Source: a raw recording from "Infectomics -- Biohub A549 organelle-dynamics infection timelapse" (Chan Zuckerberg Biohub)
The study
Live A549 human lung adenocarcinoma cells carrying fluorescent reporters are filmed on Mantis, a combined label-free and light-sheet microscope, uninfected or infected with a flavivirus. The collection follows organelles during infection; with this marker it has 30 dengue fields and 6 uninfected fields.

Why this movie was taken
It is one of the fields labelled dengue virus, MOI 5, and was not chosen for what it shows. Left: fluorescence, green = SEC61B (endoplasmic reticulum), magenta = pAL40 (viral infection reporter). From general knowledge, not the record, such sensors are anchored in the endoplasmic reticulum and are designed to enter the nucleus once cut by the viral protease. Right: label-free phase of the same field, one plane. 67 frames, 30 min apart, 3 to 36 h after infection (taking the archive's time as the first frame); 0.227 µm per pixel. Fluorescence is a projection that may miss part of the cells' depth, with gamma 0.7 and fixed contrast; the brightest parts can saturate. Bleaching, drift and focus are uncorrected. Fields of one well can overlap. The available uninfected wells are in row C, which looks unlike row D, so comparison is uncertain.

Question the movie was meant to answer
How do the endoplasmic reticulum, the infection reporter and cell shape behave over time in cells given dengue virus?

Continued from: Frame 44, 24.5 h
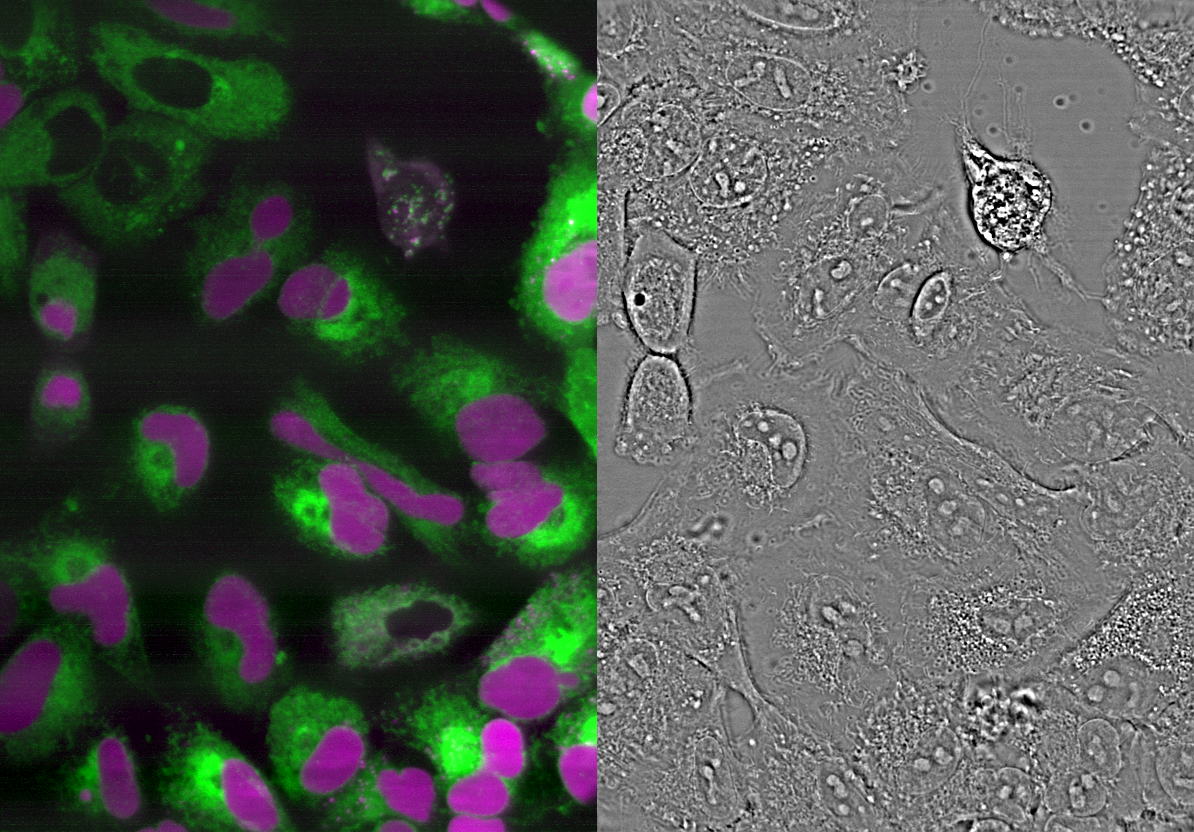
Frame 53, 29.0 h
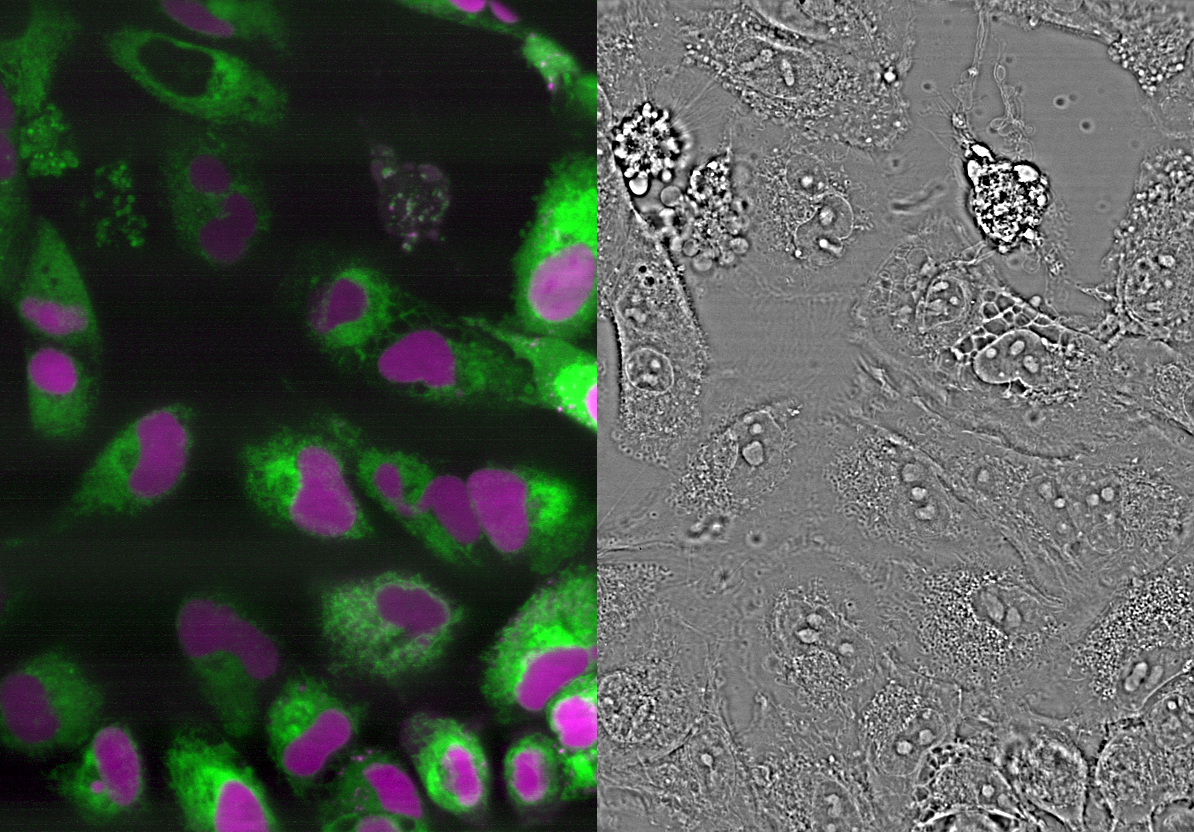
Death now reaches the SEC61B-rich cluster. One member breaks into refractile blebs and ER fragments between 25 and 26 h, the second between 28 and 29 h; both had dark nuclei beforehand, so the sensor cannot predict death in cells that express little of it. Apoptosis fits, possibly virus-driven; the third member survives.

The rosette cell's remodelled nucleus, dark until 25 h, gains sensor from 26 h through 29 h without mitosis, while its ER stays spread. Importable sensor is probably accumulating, making it a late protease candidate.

Two cells near the dead sensor-rich cell fill with closely packed compartments in phase from about 27 h, matched by holes in the SEC61B mesh. Swollen endosomes or dilated ER could cause this, as infection stress or otherwise.

Mitosis continues: a lower-right cell has its sensor dispersed through the cytoplasm at 28 h and is replaced at 29 h by two compact, probable daughters, while the left-edge daughters have respread.

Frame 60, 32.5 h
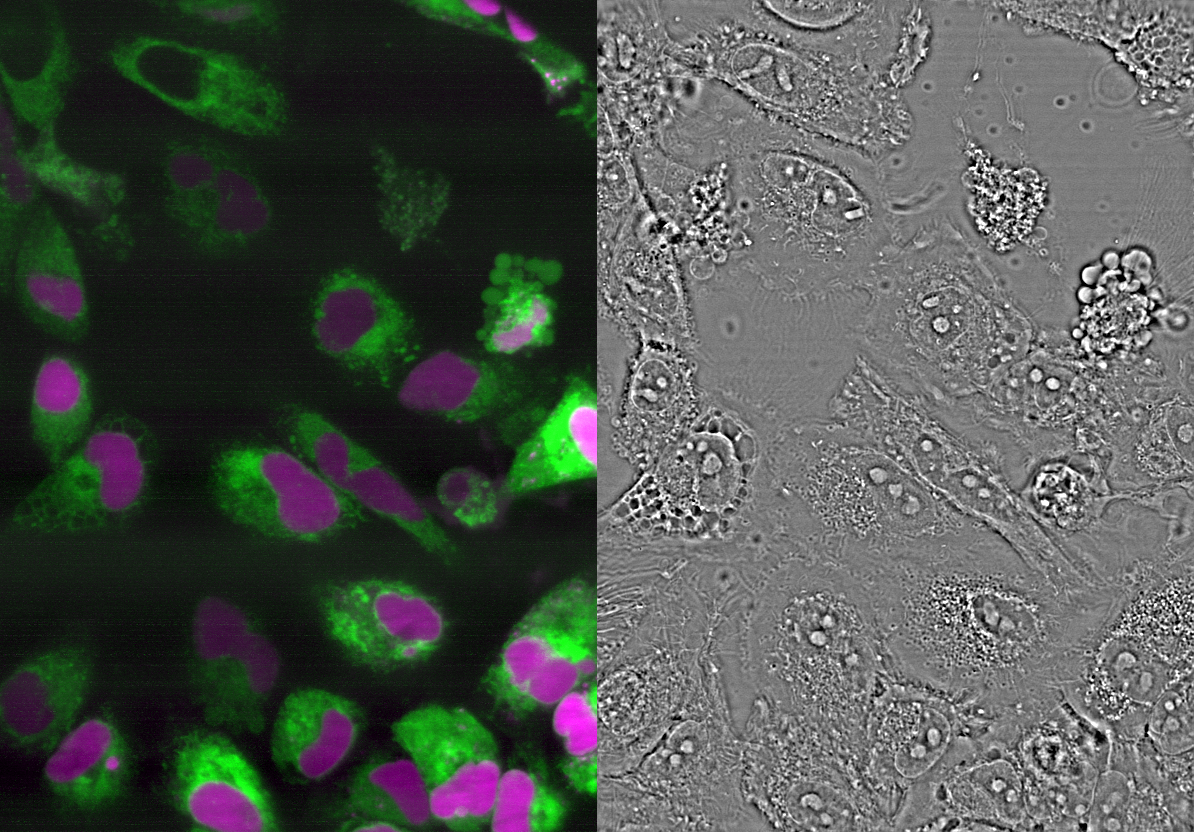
Two more cells fail, by different courses. At the right edge, the upper SEC61B-rich cell keeps a sensor-filled nucleus through 32 h, then within half an hour shrinks into ER fragments with large blebs, its remaining sensor irregular at the centre. Apoptosis fits, and its lower neighbour, with an even brighter nucleus, survives. Beside the spindle cell whose dumbbell nucleus now looks like two bodies, a spread daughter of the notched-nucleus cell rounds on retraction fibres between 30 and 30.5 h but keeps a small bounded nucleus and never divides. It slowly shrinks and loses sensor, favouring death over mitosis. Both had long carried nuclear sensor, so infection probably contributes, but it is unproven.

Vacuolation proves reversible: the two filled cells clear most compartments by 31.5 h and survive. The lone cell at the left gains its own by 32.5 h, with SEC61B meshing around them and its nucleus intact, so they are a transient stress or trafficking state rather than a commitment to death.

The rosette cell's nucleus brightens further, strengthening it as a late protease candidate. The compact lower-right pair spreads with full nuclei, supporting division.

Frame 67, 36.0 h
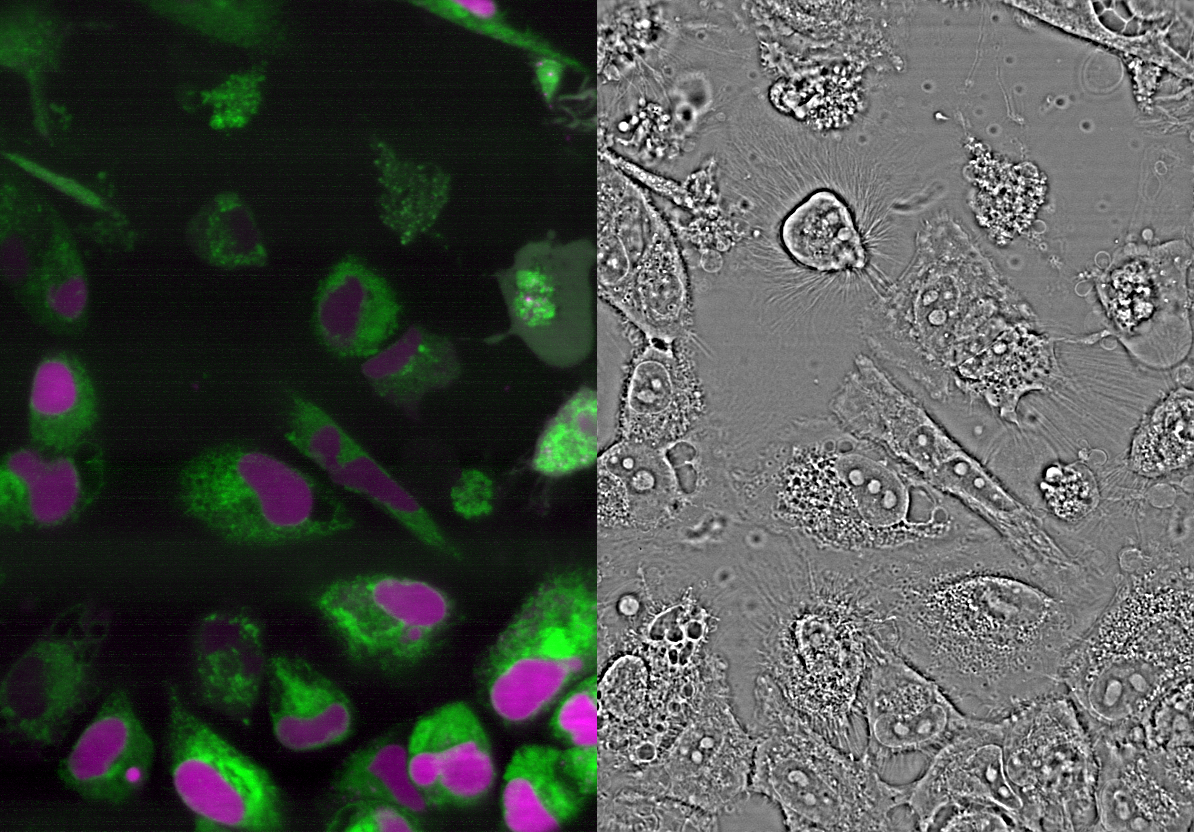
Death spreads while much of the lower group survives with bright nuclei. Along the top, a SEC61B-rich cell at the corner blebs and fragments by 33 h, and the last member of the SEC61B-rich cluster follows by 33.5 h. That member's nucleus was dark to the end, as in the rest of the cluster, so visible nuclear sensor is not a prerequisite for death; cells with so little sensor could still be infected. The bright lower right-edge cell is spread at 34 h, but by 34.5 h it contracts on fibres and its nucleus loses sensor, most of it by 35 h. A bounded nuclear space persists through 36 h, favouring envelope leakage and early death over mitosis, though neither is proven. Its dead neighbour's blebs give way to one large balloon, probably as membranes fail, and the shrunken rounded cell also balloons and loses its nucleus, strengthening the death reading.

By 36 h three dimmer cells have contracted and lost ER spread; their fate is open. The lone left cell clears most vacuoles, while others gain them, again showing reversible stress. Dengue probably links these events: a second dengue field shows similar deaths, while a probably uninfected field filmed alike stays largely intact. Without a viral stain or a certain control, it remains unproven.

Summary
Dengue translates its polyprotein at the ER and cuts it there with viral protease, so this reporter should move from ER to nucleus as protease accumulates. At 3 h the sensor is mostly cytoplasmic and punctate, and SEC61B forms perinuclear networks. From about 7 to 9 h sensor enters many nuclei at once, in dividing and nondividing cells, and by 14 h most cells with visible sensor have filled nuclei; a few respond much later, at 19 h and 26 h. The cells meanwhile migrate and divide; divisions seen around 4–4.5, 8–12.5, 21.5–24.5 and 28–29 h, and probably 7 h, show that dengue exposure does not generally block the cycle. From about 12 h many cells gather ER into a compact juxtanuclear mass that indents the nucleus, often reversibly; this peaks at 14–16 h. Death begins at 21–21.5 h, when one cell blebs and fragments, and recurs through 36 h among cells with bright and dark nuclei. By 36 h the upper layer is sparse and contracted, while many lower cells survive with strong nuclear sensor. Viral damage is the likeliest driver.

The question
The movie answers most of it. The median nuclear signal, relative to the perinuclear signal, is 0.7–0.8 up to 6 h, about 1 at 7.5 h, over 2 at 10.5 h and about 3 by 12–14 h. This matches nuclear entry from about 8 h, half complete near 14 h, reported in other dengue-infected cells [PMC9640912]. ER compaction follows entry by a few hours, and death by about twelve. A second dengue field (well D4) shows the same nuclear entry, ER compaction and deaths. A field from well D2, labelled dengue but probably uninfected, keeps its ratio near 0.5–0.6 to 36 h, divides without filling its nuclei, shows no ER compaction and stays largely intact. Division, cell thickness or illumination alone therefore do not explain the sequence; here too, daughters formed at 4.5 h and 7 h re-enclosed dim nuclei. The limits are that D2's label is doubtful, the labelled controls in row C look different, and no viral stain was used. SEC61B-rich cells with almost no sensor die with dark nuclei, so a negative reporter does not exclude infection. Bleaching probably contributes to late dimming of both markers.

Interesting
1. The rosette cell probably rebuilds a misshapen nucleus. Its compartments multiply by 9 h, merge by 21.5 h and form a nucleolus-bearing oval by 24.5 h, which gains sensor from 26 h, over fifteen hours after most neighbours. Envelope remodelling, then recovered import or late protease activity, could explain this; confidence is moderate. Label DNA, lamin and an import cargo.

2. Compact ER indents and folds nuclei, and some reopen within an hour. The brightest ER relative to typical ER rises by about 60% between 9 and 14 h in this field and similarly in the second dengue field, but not in the D2 field, so viral factories are favoured. In other cells, Zika virus gathers ER beside the nucleus without microtubules [PMC10754076]; centrosomal transport and crowding may still shape the result. Label centrosomes and double-stranded RNA, perturb dynein or microtubules, and compare certain uninfected cells.

3. Vacuoles fill several cells from about 27 h, then largely clear in some that survive. This suggests temporary endosomal or ER stress rather than commitment to death. Reversibility is fairly certain, vacuole identity is not. Label endosomes, lysosomes and ER lumen, and test whether protease-inactive virus or illumination alone produces them.

